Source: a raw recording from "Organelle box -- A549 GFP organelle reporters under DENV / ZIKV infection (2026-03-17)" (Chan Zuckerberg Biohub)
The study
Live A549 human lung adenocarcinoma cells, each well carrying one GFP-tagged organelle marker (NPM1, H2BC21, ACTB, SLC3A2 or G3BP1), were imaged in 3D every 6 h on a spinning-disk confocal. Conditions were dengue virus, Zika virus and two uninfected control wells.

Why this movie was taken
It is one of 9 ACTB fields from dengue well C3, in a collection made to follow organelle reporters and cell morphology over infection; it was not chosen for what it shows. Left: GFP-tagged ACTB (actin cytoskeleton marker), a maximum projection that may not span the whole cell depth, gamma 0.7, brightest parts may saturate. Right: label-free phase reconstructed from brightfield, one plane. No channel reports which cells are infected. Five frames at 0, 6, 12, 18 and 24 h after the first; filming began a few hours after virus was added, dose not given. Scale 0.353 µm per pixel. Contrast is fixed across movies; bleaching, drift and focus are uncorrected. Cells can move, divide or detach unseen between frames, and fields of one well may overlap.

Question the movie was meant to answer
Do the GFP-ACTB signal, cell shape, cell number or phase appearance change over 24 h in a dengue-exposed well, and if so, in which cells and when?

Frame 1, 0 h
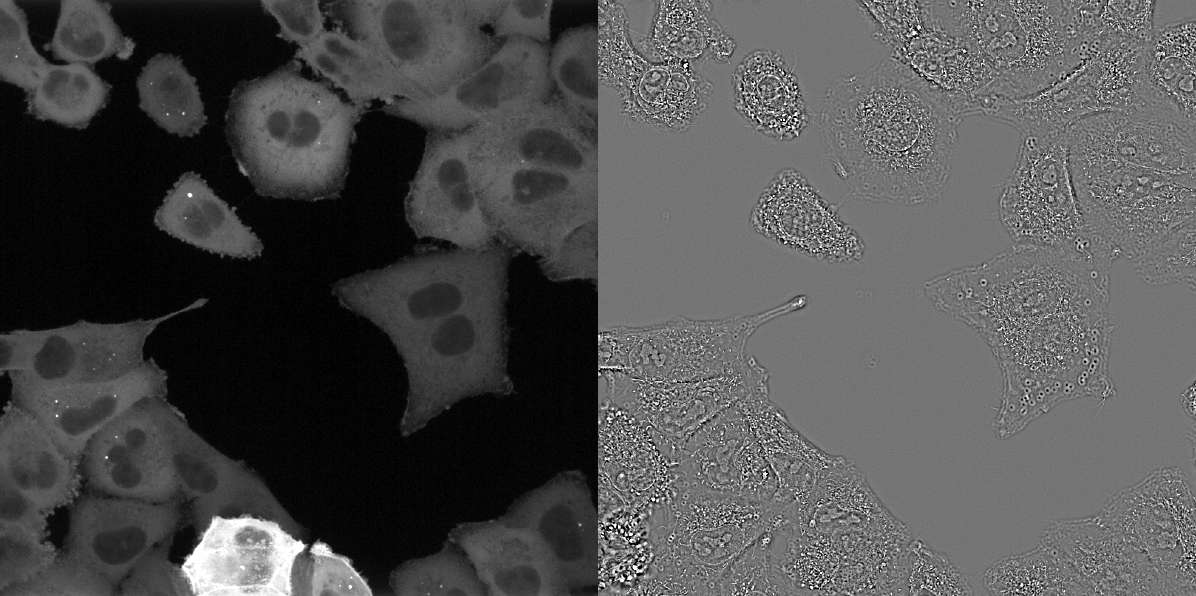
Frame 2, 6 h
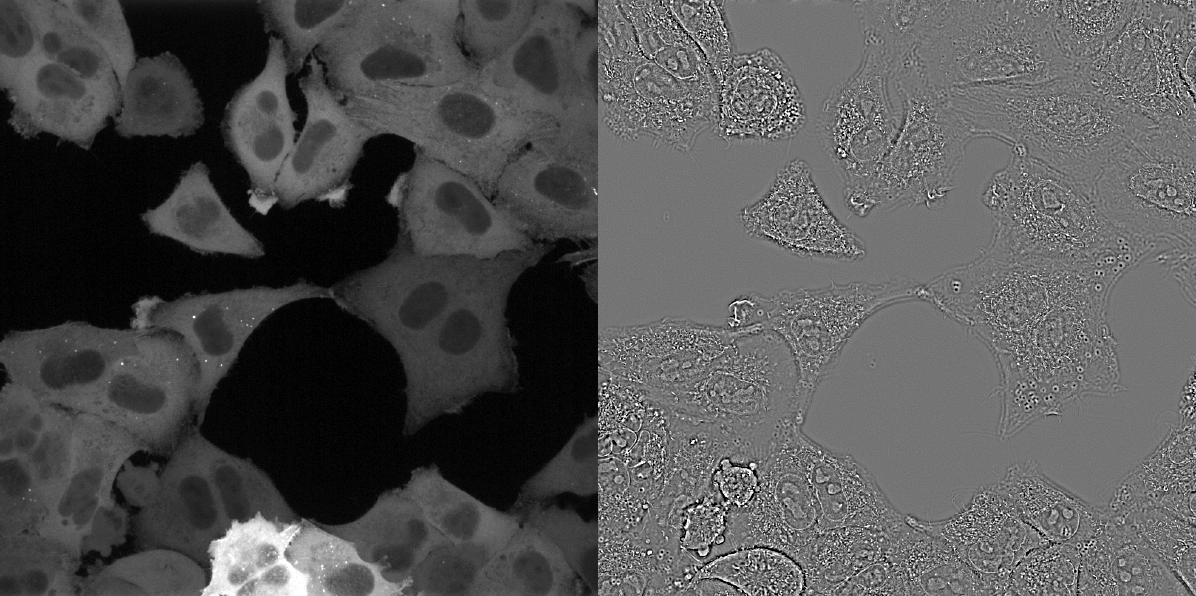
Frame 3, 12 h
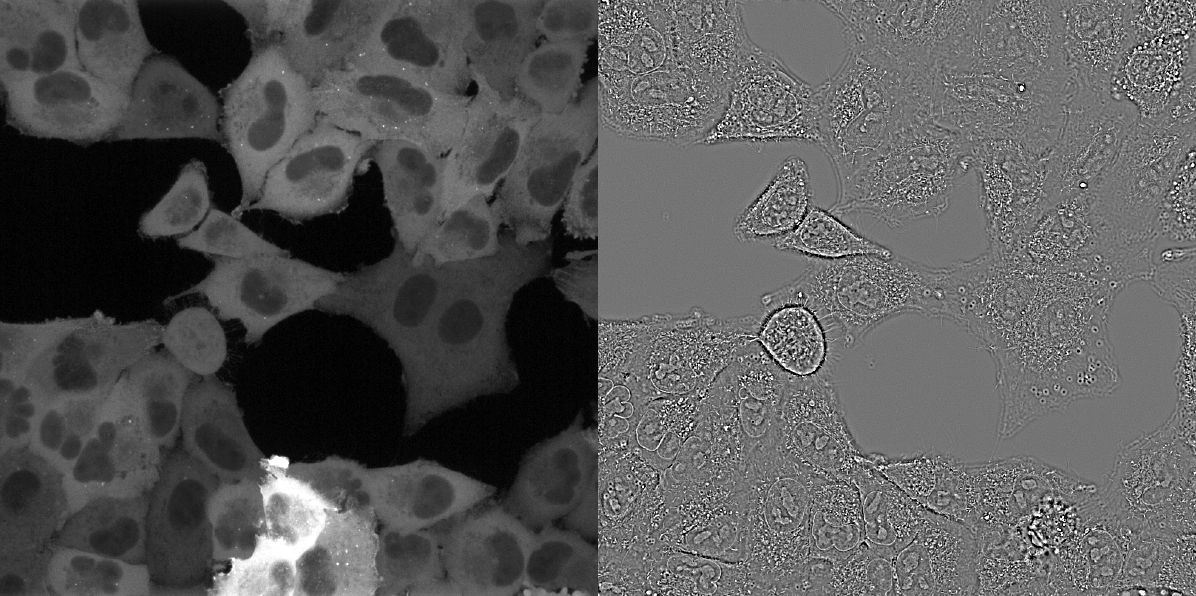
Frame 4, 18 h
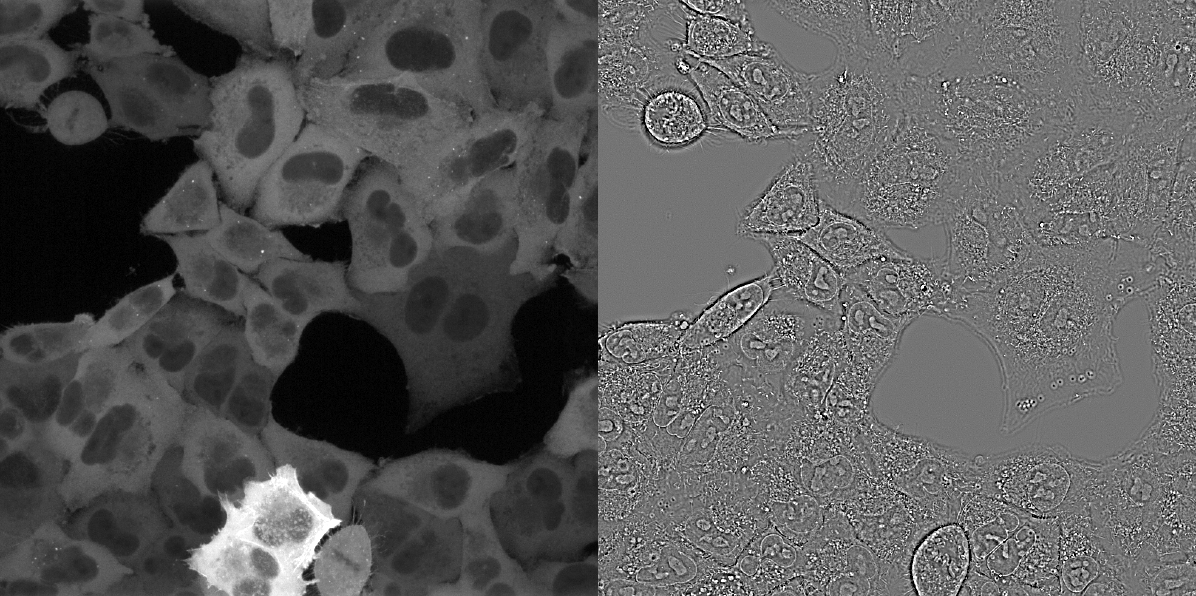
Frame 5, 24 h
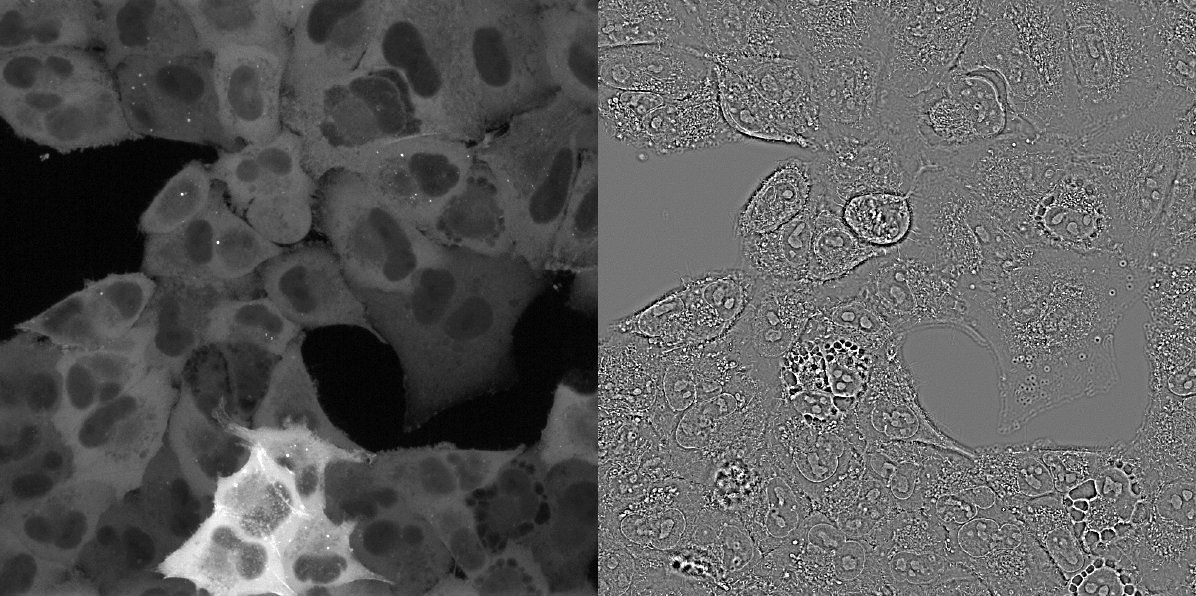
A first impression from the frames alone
Perinuclear vacuolation appears in several separated cells within one 6 h interval. Seen: no perinuclear vacuole rings are visible in these regions at 18 h. By 24 h several cells in three separate places carry packed, sharp-walled compartments around the nucleus, and GFP-ACTB is excluded from many of them. Known: Zika makes ER-derived vacuoles, and dengue stresses the ER. Inference: near-synchronous onset in distant cells fits a shared clock, such as a first round of infection begun when virus was added, better than slow spread from one focus. Swollen endolysosomes, macropinosomes or medium stress remain possible. Five frames cannot resolve true synchrony.

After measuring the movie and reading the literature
Dengue-well cells grow packed vacuoles by 24 h
In one dengue-exposed well, a few scattered lung cells gained packed compartments beside and around the nucleus between 18 and 24 h of filming, clearly in two of three fields viewed, and the two uninfected fields viewed did not show this.

Untested first: no channel reports infection, ER or lysosomes, so cause and membrane identity cannot be settled here, and there is one well per virus.

Most cells in this dengue-exposed field look ordinary at 24 h, but five cells at three sites carry packed, thin-walled compartments beside and around the nucleus that are not seen in the same regions at 18 h. They are dark in phase, and median GFP inside relative to the surround falls from 0.97-1.05 to 0.83-0.91. Single objects are noisier: the detector also finds small objects at 18 h, and the GFP criterion separates the two times clearly only at lower right.

Objects both phase-dark and GFP-excluding rise over the last interval from 12 to 56 here, 7 to 29 in DENV_0 and 20 to 59 in the Zika field. DENV_5 goes from 14 to 10 and has one weak cell by eye. Controls end at 1 and 6, with no vacuole rings seen. The counts include clumps and cell edges. Controls match this field in coverage, but DENV_0 and Zika are denser, so crowding remains possible.

Could the image processing make this? The GFP is a maximum projection and the phase one plane. Focus alone is unlikely, since both channels change together and neighbours do not. Projection could hide small vacuoles at 18 h, so 6 h is an upper-level reading of visible onset, and a shell cannot be told from a ring in depth.

In 5 of 9 vacuolated dengue cells the vacuoles line the border of the zone holding nucleus and organelles; in the other 4 they fill or crowd it. A549 cells with West Nile or Zika form a microtubule cage around replication vesicles and nucleus, and vimentin cages are stated for dengue. A link is inference.

The best explanation is ER swelling late in a first cycle, as reported for Zika, about 50%. Endosomal vacuoles and well stress remain. The first reader's observation stands; the shared clock is only partly supported, because one of three dengue fields does not rise, Zika begins earlier, the pair are neighbours, and filming stops where the effect begins.

The record has no paper. The nearest paper opened, PMC7508361, shows Zika vacuolation in myoblasts. Ten searches found no report of dengue vacuoles in A549, but papers were only sampled by keyword. New here is the live dengue-well case and its layout: a new case of a known kind. ER, LAMP1, vimentin and NS3 or dsRNA labelling in replicate wells would decide it.

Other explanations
(1) Macropinosomes or swollen endolysosomes, with or without virus: about 25%. For: phase-dark lumens that exclude cytosol. Against, weakly: they lie beside the nucleus and organelle zone, not at the cell edge. Untested. (2) Well effect, crowding or medium stress rather than infection: about 20%. For: one well per virus, two control fields, and the fields with most vacuoles include the densest: coverage at 24 h is ZIKV_3 0.99, DENV_0 0.93, DENV_6 0.87, DENV_5 0.82. Against: controls at 0.87 and 0.88 match DENV_6 and have none. (3) Focus, projection or display artefact: about 2%; two channels agree. (4) Lipid droplets: about 3%; expected bright rather than dark in this phase image (inference). (5) Spread from one focus: disfavoured by three separate sites, not excluded at 6 h sampling.

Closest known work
Nearest opened: PMC7508361 (passages read): Zika in primary myoblasts, strong vacuolization at 48 h with paraptosis-like features; same morphology class, different virus and cell. PMC6971992 (passages read): review stating that Zika forms extensive ER-derived vacuoles. Both cite Monel 2017 (PMC5470047), which could not be opened. PMC13288479 (passages read): in A549, West Nile and Zika replication vesicles cluster at the MTOC, and a microtubule cage surrounds them and the nucleus; same cell line, vacuole rings and dengue not mentioned in passages returned. PMC12968617 (passages read): states vimentin cages for dengue and Zika; vacuolation not reported in passages returned. PMC11496782 (passages read): label-free imaging of Japanese encephalitis virus in Vero cells; vacuoles not mentioned in passages returned. PMC8121593 (abstract only): dengue exposure vacuolates blood phagocytes through TNF-alpha. Left as new: live, label-free appearance of packed vacuoles in a dengue-exposed A549 well, and their layout.

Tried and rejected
Cluster detector: failed on obvious cells. Simple dark-blob counts: same trend, but DENV_5 reached 18 at 6 h, when blebbing, rounded cells are in view, so GFP exclusion was added; DENV_5 then still showed no rise. Phase correlation for overlap and drift: no method contrast between within-field and between-field pairs (10.7-12.8), so it says nothing. Not done: blind scoring, cell counts, cell tracking, the other four listed movies, inspection by eye of 6 h frames in DENV_0, Zika and control fields, and of control GFP. Synchrony and spread cannot be tested with five frames.

